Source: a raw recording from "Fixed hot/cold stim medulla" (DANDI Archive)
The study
The authors image live larval zebrafish by two-photon microscopy while the water flowing past is warmed and cooled, asking how medulla neurons represent hot and cold. Planes through the hindbrain were recorded one after another, each during its own run of the same roughly 18 min temperature sequence.

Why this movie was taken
It is one plane of that collection, not chosen for what it shows. The larva is 6 days old, nac -/-, Elavl3-H2B:GCaMP6s: the calcium indicator sits in neuronal nuclei, so each small spot is a nucleus, brighter when its neuron is active. One grey panel, aimed at the medulla; neighbouring regions may be included, and the view may be rotated or mirrored. It has 171 frames, each a 6.3 s average of 15 raw frames, 0-1068 s; 0.893 µm per pixel. Fast events are blurred; speckle is photon noise. Contrast is fixed; motion and bleaching are uncorrected, so focus may drift. Approximate temperatures: 24.6 °C until 26 s; 18.5 at 77 s; 25.1 at 102 s; 30.5 at 160 s; 28.4 at 194 s; 33.5 at 216 s; 31.8 at 318 s; 18.3 at 413 s, held to 496 s; 25.1 from 542 to 626 s; about 32 from 655 to 743 s; 25.3 at 808 s; 18 from 920 to 971 s; 28.9 at 1007 s; 25.1 at 1051 s; 30.2 at the end.

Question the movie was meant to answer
Does the brightness of nuclei in this plane change with water temperature, and if so, which nuclei, where and when?

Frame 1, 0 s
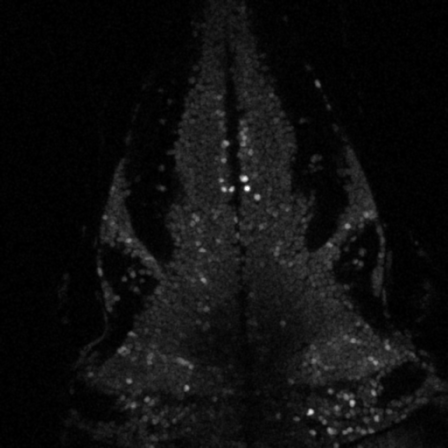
This plane cuts horizontally through the hindbrain of a 6-day-old larva. The medulla probably tapers toward the spinal cord at the narrow end, while the broad end probably reaches the cerebellum and the edge of the midbrain. Densely packed neuronal nuclei flank the midline; the dark lateral spaces holding only scattered nuclei are probably largely neuropil, where axons and dendrites lack the nuclear indicator.

A larva is an ectotherm, so water temperature sets its body temperature and must be monitored. In other larval zebrafish work, trigeminal sensory neurons report heating to hindbrain circuits, which extract temperature level and rate of change and shape swimming. Spiking admits calcium, which reaches the nucleus and brightens H2B:GCaMP6s over seconds. The experiment will ask which medullary neurons follow warming, cooling or both.

At about 24.6 °C, before the first temperature change, most neurons sit at a low, even signal. A small minority stand out: a bilateral cluster hugging the midline of the medulla, scattered cells farther rostrally, and a group at the broad end, richer on one side, perhaps because the plane is tilted. These may be tonically active or simply express more indicator; one frame cannot decide, so only changes repeated with temperature will implicate thermal signalling.

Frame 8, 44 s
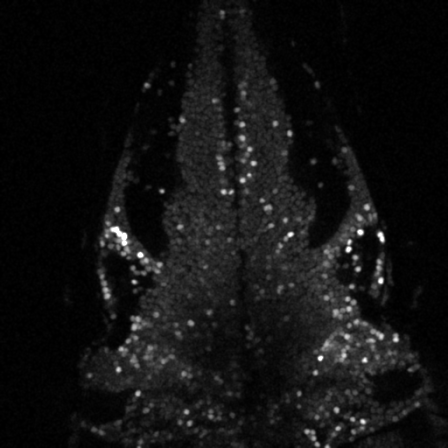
Cooling of the water, which begins at about 26 s, probably recruits neurons along the lateral hindbrain on both sides. By 44 s the bath has fallen by roughly 2 °C, and the tissue between the lateral neuropils and along the outer rim contains many bright nuclei. One side's lateral cluster leads, rising near cooling onset; the opposite rim and the broad rostrolateral region, perhaps near the cerebellum, follow by 38–44 s.

Focus shifted before about 25 s, replacing some nuclei, but the anatomy then stays nearly steady while these cells keep brightening, so most of this later rise is probably calcium entry. Most neighbours stay dim, which argues against a general thermal effect on GCaMP. Cold-sensitive trigeminal input could drive these cells, but swimming-related or spontaneous activity remains possible.

Periventricular medullary neurons beside the midline remain active, but they were bright before cooling and their membership changed with focus, so they cannot yet be called cold-responsive.

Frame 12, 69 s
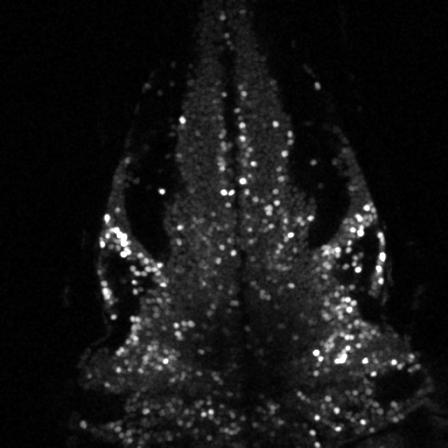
Cooling is now accompanied by broader recruitment, as the bath falls from about 22.5 to 19.5 °C. On both sides, neurons between the lateral neuropils brighten and gain active neighbours. A dense group just rostral to them and the rostrolateral clusters strengthen mainly by 57 s, and most stay bright to 69 s. Scattered neurons inside the hindbrain and along the medulla's lateral edge join from 50 s onward, more clearly on one side.

Because the fall in temperature is roughly steady, progressive recruitment would fit neurons with different cold thresholds, or a circuit accumulating cold input. However, slow nuclear calcium and indicator kinetics could also stretch a brief response into a lasting rise.

Periventricular medullary neurons brighten more gradually. Their most conspicuous pair, straddling the midline, was already as bright at 6 s in 24.6 °C water, dimmed as focus moved and has now returned, so its rise cannot be credited to cold. A few rostrolateral neurons fade, so the change is not uniform; slight focus change may contribute. Rewarming after 77 s will test whether these cells follow cooling.

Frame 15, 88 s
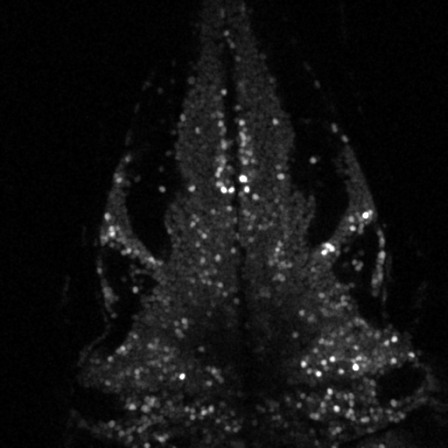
The lateral cold-associated neurons lose activity as the bath turns from cooling to warming. The bilateral clusters between the neuropils and the group just rostral to them remain largely bright at 75 s, near the 18.5 °C minimum, then dim at 82 s and fade widely by 88 s. The water is then only about 21 °C, a temperature at which many were bright during cooling. This asymmetry suggests sensitivity to falling temperature rather than cold level alone, although adaptation, or inhibition by warming, could also produce it. The tissue shifts slightly, so focus drift may add to the loss.

A second population responds later. Scattered neurons in the hindbrain between the neuropils are most numerous at 75–82 s, at and just after the minimum, and are still about half as numerous at 88 s. They may need deeper cold, or integrate it for longer. A small clump at the medial end of one lateral cluster also outlasts its neighbours.

Periventricular medullary neurons lag further: the group is brightest at 82 s and little weaker at 88 s, when more of its cells are bright than at 0 s in a similar plane. A slow cold response fits, on top of a few cells, including the midline pair, that were bright before cooling.

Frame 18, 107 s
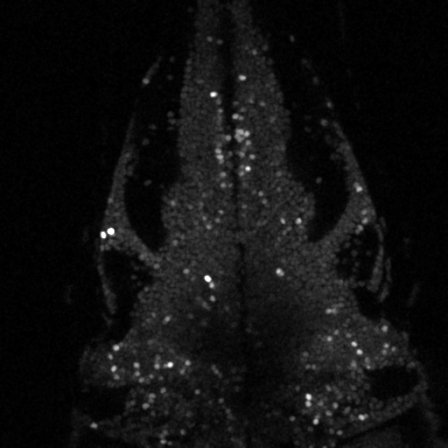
Rewarming is accompanied by a further collapse of the cold-associated lateral activity as the bath returns to about 25 °C. The clump at the medial end of one lateral cluster, which outlasted its neighbours, dims by 94 s and is nearly gone by 101 s, so its persistence was probably a delayed offset rather than an independent response. Rostrolateral activity also thins, though some cells flare briefly.

A few neurons do the opposite. A tight pair beside the midline in the rostral hindbrain brightens through 94–101 s and stays lit; a small group across the midline appears at 101 s and strengthens by 107 s. Two neurons on one lateral rim brighten abruptly by 101 s. These are candidates for warming-driven or cold-offset (rebound) responses.

The plane is clearly changing, however: the neuropil borders shift and the prominent midline pair disappears, so its loss cannot be read as inactivation. The first pair, traceable throughout, is the strongest candidate; continued heating should test it.

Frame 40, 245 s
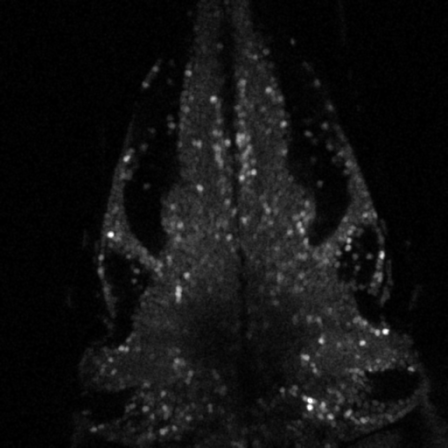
The larva's hindbrain shows two brief, broad activations, only one of them linked to heat. At 119 s, with the bath near 24.5 °C and falling slowly, neurons across the rostral medulla, the hindbrain and both lateral clusters brighten together. The lateral clusters quieten within about 12 s, while scattered hindbrain neurons fade by 144 s. Nuclei are smeared at 119 s, so the larva probably moved; a swim or arousal event fits better than temperature.

Heating from 24 to about 30 °C by 157 s then leaves the field sparse, and the lateral cooling network stays almost silent through the slow fall from about 30 to 28.4 °C, so mild cooling at high temperature is not enough. A second wave spreads through the medulla and lateral clusters on both sides at 220 s, just after the bath reaches 33.5 °C. This fits a high heat threshold, but nuclei are again blurred and the plane jumps, so movement may drive it or accompany it. Much of it is gone by 226 s. More medullary nuclei are bright up to 245 s than before the heat peak, either from lasting heat drive or because a new plane is in view.

The rostral pair beside the midline stays bright to 132 s and is dark by 144–151 s as heating begins, in a plane similar to that at 107 s. It therefore follows rewarming from cold rather than warmth itself.

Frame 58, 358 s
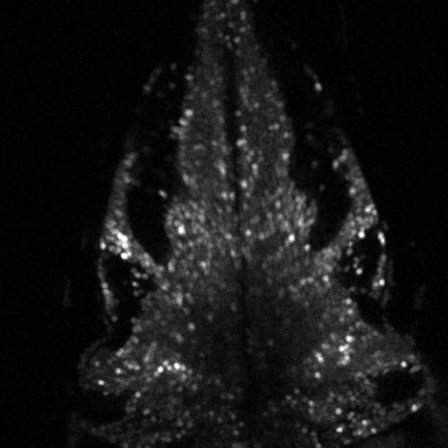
Renewed cooling reactivates the cold-associated neurons while the larva is still warm. During the slow drift from about 33 to 32 °C, until 318 s, most neurons stay dim and the active set changes little, so the earlier heat recruitment is not sustained. As the bath starts to fall, the lateral cluster between the neuropils on one side and nearby rostrolateral neurons brighten by 339 s, at about 29 °C, with anatomy almost unchanged. By 358 s, near 26 °C, both sides, the hindbrain between them and scattered medullary cells are bright.

These temperatures exceed the quiet 24.6 °C baseline, which strengthens sensitivity to falling temperature over absolute cold; inhibition lifting as heat ends could contribute. At 358 s the nuclei are streaked, so the larva probably moved and a swim-related burst may be added to the cooling response; this frame's extent is less certain than the 339 s onset.

A tight column of neurons in the lateral rostral hindbrain is bright through the warm period from about 257 s to 345 s and weakens as the bath cools through 27–26 °C. It may be heat-sustained, but it came into view with the change of plane near 239 s, so its onset cannot be tested.

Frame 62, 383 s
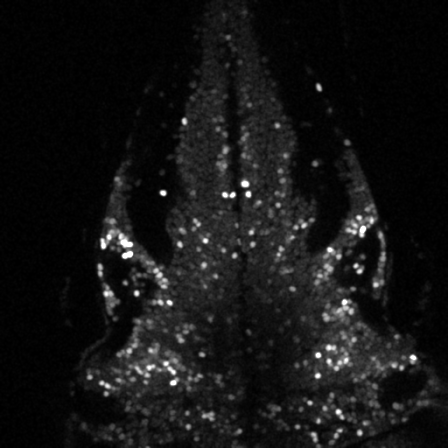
The lateral hindbrain neurons keep firing as the bath falls from about 26 to 22.5 °C, and recruitment becomes more selective. From 371 s the plane is nearly steady. On both sides, the clusters between the lateral neuropils stay bright while the groups just rostral to them and the rostrolateral populations strengthen, and scattered hindbrain neurons join by 383 s. Many are bright at 371 s, near 24.3 °C, about the temperature at which most were quiet before the first cooling. This matched comparison supports sensitivity to falling temperature or to recent heat, rather than to absolute cold.

The denser activity in the hindbrain between the clusters persists at 364 s but is lost by 371 s as the plane changes, so the breadth I reported at 358 s was probably partly focus or a brief swimming- or arousal-related response. Four periventricular neurons flanking the midline also stand out by 371 s, probably because focus has returned to cells that were bright at 0 s. They now sit at the top of the recorded brightness range, so a further rise would not show; dimmer periventricular neighbours do brighten slowly as cooling continues.

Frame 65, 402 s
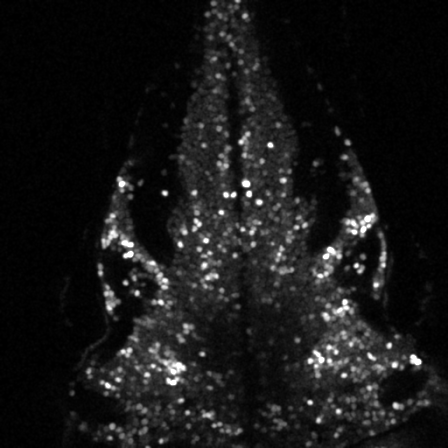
Cooling is now joined by a sudden, broad recruitment of the medulla as the bath falls from about 22.6 to 20 °C. Through 390 s the active set barely changes. At 396 s a few neurons beside the midline and in paired groups medial to the lateral neuropils brighten, and by 402 s many more are active on both sides, reaching the narrow caudal end that had been almost silent. The lateral cold-associated clusters stay bright throughout, so they precede this wave by tens of seconds.

The abrupt step during a steady temperature fall fits a cold threshold near 20 °C, or a swim or arousal event engaging premotor circuits; the lack of behavioural data leaves both open. The four periventricular neurons keep their positions and brightness, so focus alone is unlikely to explain the medullary change. Rostrolateral and rim nuclei are partly replaced, however, suggesting slight tilt or drift, and their changes are less secure. Holding the bath cold should show whether this wave lasts.

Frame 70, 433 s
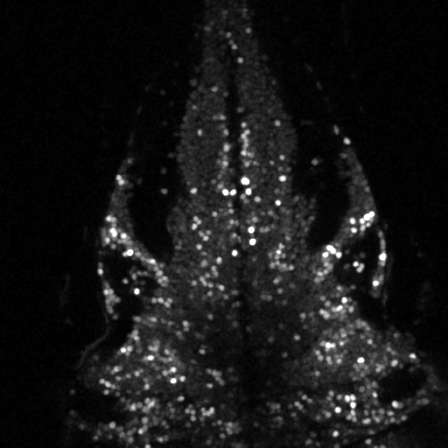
The medullary recruitment proves transient: it stays strong to about 415 s as the bath reaches 18.3 °C, then fades from 421 s, and by 433 s the caudal medulla is again nearly quiet although the water is still cold. Sustained firing below a cold threshold therefore looks unlikely for most of these neurons. Adaptation once cooling stops, or calcium clearing after a swim or arousal event, fits better. The four periventricular neurons remain bright through only a slight shift, so focus loss alone is a poor explanation.

The lateral clusters between the neuropils thin and dim but retain many active cells about 20 s after cooling ends, whereas rewarming largely silenced them within about 11 s. They may combine a cooling-rate response with some cold-level drive. Dense rostrolateral groups fade from 421 s, though nuclei are partly replaced there.

Conversely, a pair beside the midline, just rostral to the periventricular four, was already rising before the wave, at 389–396 s, peaks near 420–427 s and stays bright, while a neuron across the midline begins to brighten from 421–427 s. These are candidates for slow integration or sustained cold. The periventricular group also grows to a peak near 421 s and keeps many bright cells.

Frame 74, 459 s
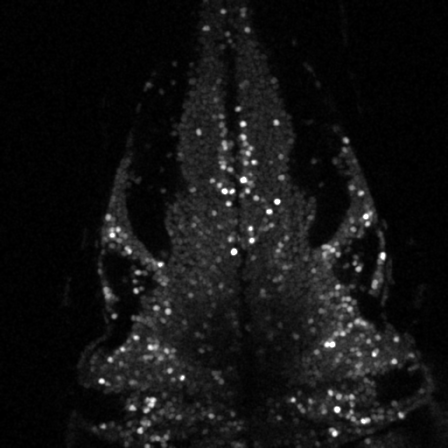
With the bath held near 18.3 °C, the cooling-recruited network keeps adapting. The paired groups medial to the lateral neuropils dim gradually from 440 s and are nearly at background by 459 s. The clusters between the neuropils lose more than half of their bright area on both sides between 433 and 459 s, as does part of the dense group just rostral to them, though each keeps a few bright neurons. A decline at constant temperature argues against cold level as the main drive, and fits cooling-rate sensitivity or adapting cold input, with slow indicator decay stretching it. Nuclei along the rim and rostrolaterally are replaced around 446 s, so focus drift probably adds to the loss.

The periventricular medullary neurons behave differently: as a group they stay about as bright at 459 s as at 433 s while the lateral clusters collapse, so they may hold a slower or more cold-level signal. A gradual change of plane swaps some of these cells, including a medullary neuron lateral to the group by 452 s, so this is a population statement.

The midline pair stays bright, its upper cell weaker, while the neuron across the midline strengthens to about 446 s and holds, a further candidate for sustained cold or slow integration.

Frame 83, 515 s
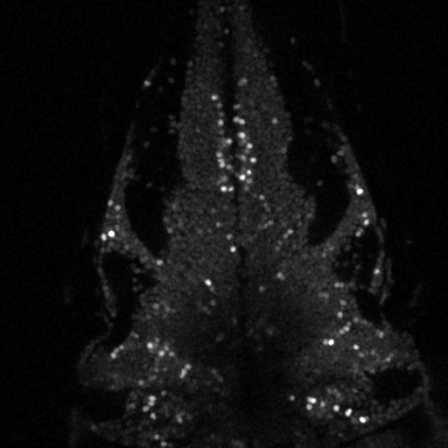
Periventricular medullary neurons now look driven by the cold itself: as a group they stay bright through the whole 18.3 °C hold, while the lateral network adapts, and they weaken as rewarming starts, with roughly a quarter of their bright area lost by 515 s, near 21 °C. The plane changes only gradually over these frames, so part of this offset is probably real, although a few cells, such as the midline pair, were also bright before any cooling.

A few rostral neurons do the same. The neuron across the midline stays bright to 503 s, joined by an adjacent cell from about 477 s, as does one neuron farther lateral and caudal. By 509–515 s the first two are weaker and the lateral one is gone.

The midline pair I proposed as sustained has faded by 477 s with the water still cold and the anatomy steady, so it adapts slowly instead.

The lateral clusters between the neuropils retain a weak glow to 503 s, then nearly vanish by 515 s, repeating their loss in the first rewarming. A rostrolateral group on one side flares during the hold, perhaps spontaneously, while its counterpart wanes. A rostral hindbrain neuron beside the midline brightens at 515 s, where a pair lit up in the first rewarming, which favours a response to warming out of cold.

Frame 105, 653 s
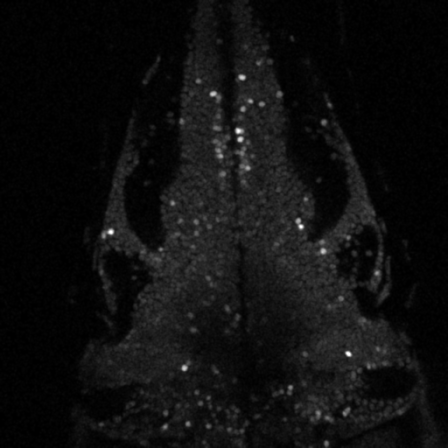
Broad recruitment now occurs without any temperature change. At 609 s, with the bath steady near 25 °C, neurons across the rostral medulla, hindbrain and lateral clusters between the neuropils brighten on both sides, and most are quiet again by 615–622 s. Nuclei are slightly smeared in that frame and the plane shifts, so a swim, arousal or other spontaneous event is likely. The similar one-frame waves at 119 and 220 s therefore cannot be assigned to temperature on their timing alone.

Heating to about 32 °C leaves activity sparse at 653 s, weakening a simple response to rapid warming, although a threshold above 32 °C remains possible.

Smaller groups fit warming better. Several neurons at one lateral edge of the rostral medulla brighten from 521 s, peak at 528–540 s as rewarming ends, fade by 584 s, and at least two at matching positions are bright again at 653 s. A rostral pair beside the midline is strong from 515 to about 565 s and gone by 578 s, in the same place as the pair in the first rewarming. It stays dark as the bath is heated from 25 to 32 °C, favouring rebound from cold over general warming, unless focus has moved. Periventricular neurons return to a sparser set by 550–560 s.

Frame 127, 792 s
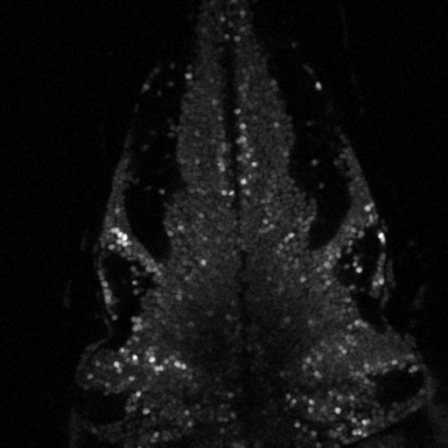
The cold-associated network switches on for a third time, again while the larva is still warm, but more weakly. Through the hold near 32 °C few lateral neurons are active. As the bath falls after 743 s, the cluster between the neuropils on one side brightens by 766 s (about 29.6 °C) and further by 792 s (about 27 °C), reaching about a quarter of its peak bright area in the first cooling. The rostrolateral band on that side follows, and the opposite side responds later and less. Recurrence well above the quiet 24.6 °C baseline strengthens the case for falling temperature over absolute cold, although the plane drifts gradually.

Two brief events interrupt the warm hold. At 659–666 s, as heating ends near 32 °C, neurons across the medulla and hindbrain brighten and fade by 672 s while the plane jumps; heat or an arousal event could drive this. At 735 s streaked nuclei indicate movement.

The warm-associated neurons at the lateral edge of the rostral medulla are bright to about 710 s and no longer stand out at 748 s, so they probably adapt during warmth, unless drift removed them. The lateral rostral column seen in the first warm hold reappears from about 703 s and fades by 785–792 s as the bath cools. This fits a warmth-sustained signal, but it shows only in this plane.

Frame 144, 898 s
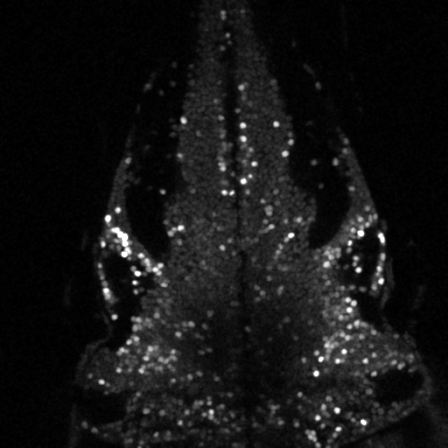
The cold-associated network switches off when cooling pauses, then returns more strongly on both sides when it resumes. The lateral clusters peak at 798–804 s, fade to a few cells by 823–829 s and remain weak through 861 s, while the bath only drifts from 25.3 to 24.2 °C. They begin recovering at 873–880 s, within about 12 s of the renewed fall after 867 s. By 898 s, near 21 °C, both lateral clusters, the groups just rostral to them, the rostrolateral populations and the rim are bright, joined by the paired groups medial to the neuropils and a few neurons along the medulla's lateral edges. The outlines and periventricular landmarks match well between 880 and 898 s, so most of this rise is probably calcium entry.

The pause matters. Activity stopped while the water stayed cooler than when it began and resumed as soon as temperature fell faster, which supports sensitivity to cooling rate or to contrast with recent temperature.

Periventricular neurons give a useful contrast: at 823–867 s, in a plane well matched to 503–515 s, they show less than half the bright area they had in the 19–21 °C water. Their earlier brightness was therefore not only focus or high expression.

Most of the caudal medulla is still quiet; the wave at 402 s began only near 20 °C, so it has not yet been tested.

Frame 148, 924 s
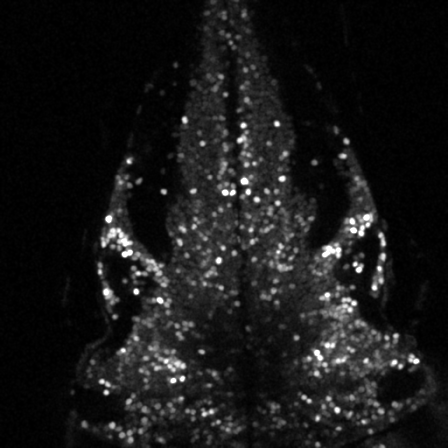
The larva's medulla and adjacent hindbrain now join the cold-associated network in another broad wave as the bath approaches its 18 °C minimum. The lateral clusters were already bright at 898 s. Neurons between the neuropils become more numerous from 905–911 s, many more are active on both sides by 917 s, and by 924 s the wave reaches the narrow caudal end. The anatomy is nearly steady, and nuclei stay sharp, so the rise is probably calcium entry rather than movement or focus.

Late recruitment between the neuropils has now accompanied all three deep coolings, near 75–82, 402–415 and 917–924 s, and it reached the caudal end in the last two. Repetition favours cold-driven premotor or arousal circuits, perhaps through swimming. It builds over about 20 s, unlike the one-frame events at 119 and 609 s, which came with smeared nuclei, so the two probably differ in origin.

A clump at the medial end of one lateral cluster brightens late, suggesting a lower threshold or slower integration. Two neurons beside the midline also rise, resembling the slowly adapting pair from the previous deep cooling, and the periventricular neurons strengthen as a group.

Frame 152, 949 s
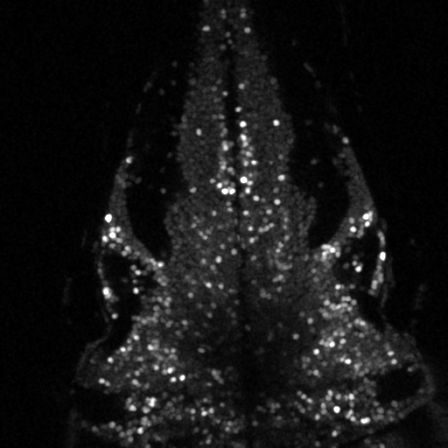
The cooling-recruited network adapts again once the bath settles near 18 °C, repeating its behaviour during the first cold hold. The narrow caudal end fades first: its active cells are down by about half at 936 s. The lateral clusters hold to about 930 s, then lose roughly half of their bright area by 949 s on both sides. Scattered cells between the neuropils decline more slowly, with about two-thirds of those active at 924 s still bright at 949 s. Decline at constant cold in two separate cycles favours sensitivity to falling temperature, or adapting cold input, over cold level for most of these neurons; slow indicator decay probably stretches the tail.

The clump at the medial end of one lateral cluster holds its brightness to about 936 s before dimming, so it again lags its neighbours.

The midline-flanking periventricular cells do not follow this decline. The group is brightest at about 936 s and remains near that level at 949 s, with additional cells standing out by 942 s, as in the first cold hold. A slow drift of the plane swaps some individual cells, including a bilateral caudal pair, but the population again looks driven by sustained cold.

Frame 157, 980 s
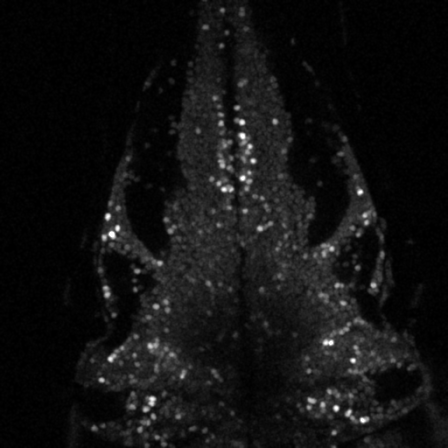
The cooling-recruited network keeps adapting through the 18 °C hold, before rewarming can explain it. The dense group just rostral to one lateral cluster fades steadily from 949 to 974 s and is nearly silent by 980 s, when the bath has reached only about 19 °C. The lateral clusters follow more slowly, keeping a few bright cells, and scattered hindbrain neurons sink toward background. Decline at constant cold again points to cooling-rate sensitivity or adapting cold input. Focus shifts slightly by 980 s, so the final drop is less secure.

The periventricular medullary neurons remain the exception. As a group they stay as bright at 974 s as at 949 s, then weaken by 980 s as the water begins to warm, repeating the end of the first cold hold. Two cycles now fit a population that follows sustained cold, although calcium clearance slowed by cold could contribute.

A few other neurons differ. A rostrolateral pair and a cell in one lateral arm stand out from 961–967 s and persist to 980 s; they precede rewarming, so late cold integration or focus is likelier than warming. Two neurons at the lateral edge of the rostral medulla stand out by 980 s, near the warm-associated group seen at 540 s; continued heating should test them.

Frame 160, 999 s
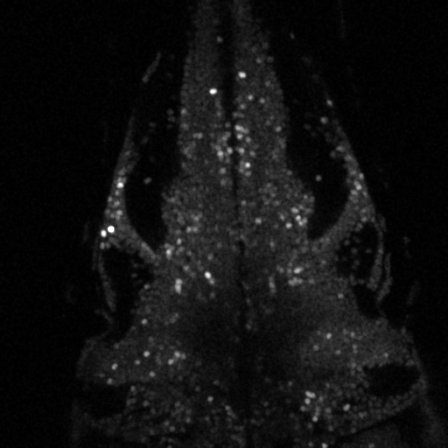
Rapid rewarming, from about 19 to 26 °C, probably shuts down much of the cold-associated network while recruiting a different, sparser set in the rostral hindbrain. The medial end of one lateral cluster and the lateral rims lose active cells by 986–993 s, and the rostrolateral groups thin by 999 s. The periventricular medullary neurons that stayed bright through the hold fade too, beginning in a plane still similar to that of the hold. A bright pair in the opposite lateral cluster persists, so shutdown is incomplete.

Beside the midline, a rostral hindbrain neuron brightens at 986 s, near 21–22 °C, strengthens by 993 s with neighbours in a short column, and stays bright. Neurons at the same site lit up in both earlier rewarmings but not when water at 24–25 °C was heated, favouring rebound from cold, or rising temperature within the cold range, over a warm threshold. By 999 s more neurons join on both sides, including a group at one lateral edge of the rostral medulla.

Focus shifts clearly and nuclei are smeared at 993–999 s, so this wider recruitment may be partly movement or a brief arousal event. The two lateral-edge neurons I flagged at 980 s fade by 986–993 s, weakening them as warming candidates.

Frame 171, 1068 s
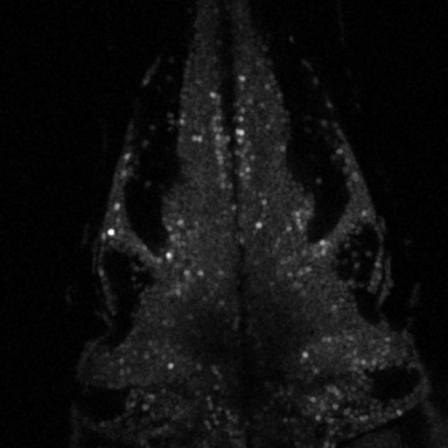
The rewarming response proves brief, and the last mild cooling recruits the cold-associated network only weakly. The broad activity of 999 s is mostly gone by 1005–1011 s as the bath reaches about 29 °C; the plane also shifted, so focus probably exaggerates the collapse. A short burst returns at 1017 s during the 29 °C hold, mainly at the edges of the rostral medulla, with blurred nuclei and another jump of the plane, so movement or arousal is likely. The rostral midline-flanking neuron persists to about 1030 s, fades by 1037–1043 s and does not return during the final heating, which fits a slowly decaying rebound from cold.

As the bath falls from 29 to 25 °C, rostrolateral neurons on one side brighten from 1024 s and become more numerous by 1055 s, while the medial end of the opposite lateral cluster shows a few weak cells. This fall is about as fast as the first cooling, which had already recruited both lateral clusters by the same drop. Cooling rate alone is therefore not enough; depth, recent cold adaptation or the different plane probably matters.

A group at one lateral edge of the rostral medulla stays bright to about 1030 s, dims by 1055 s and partly returns at 1068 s, near 30 °C. This supports warming sensitivity, although the plane shifts again then. A sparser set of periventricular neurons remains bright.

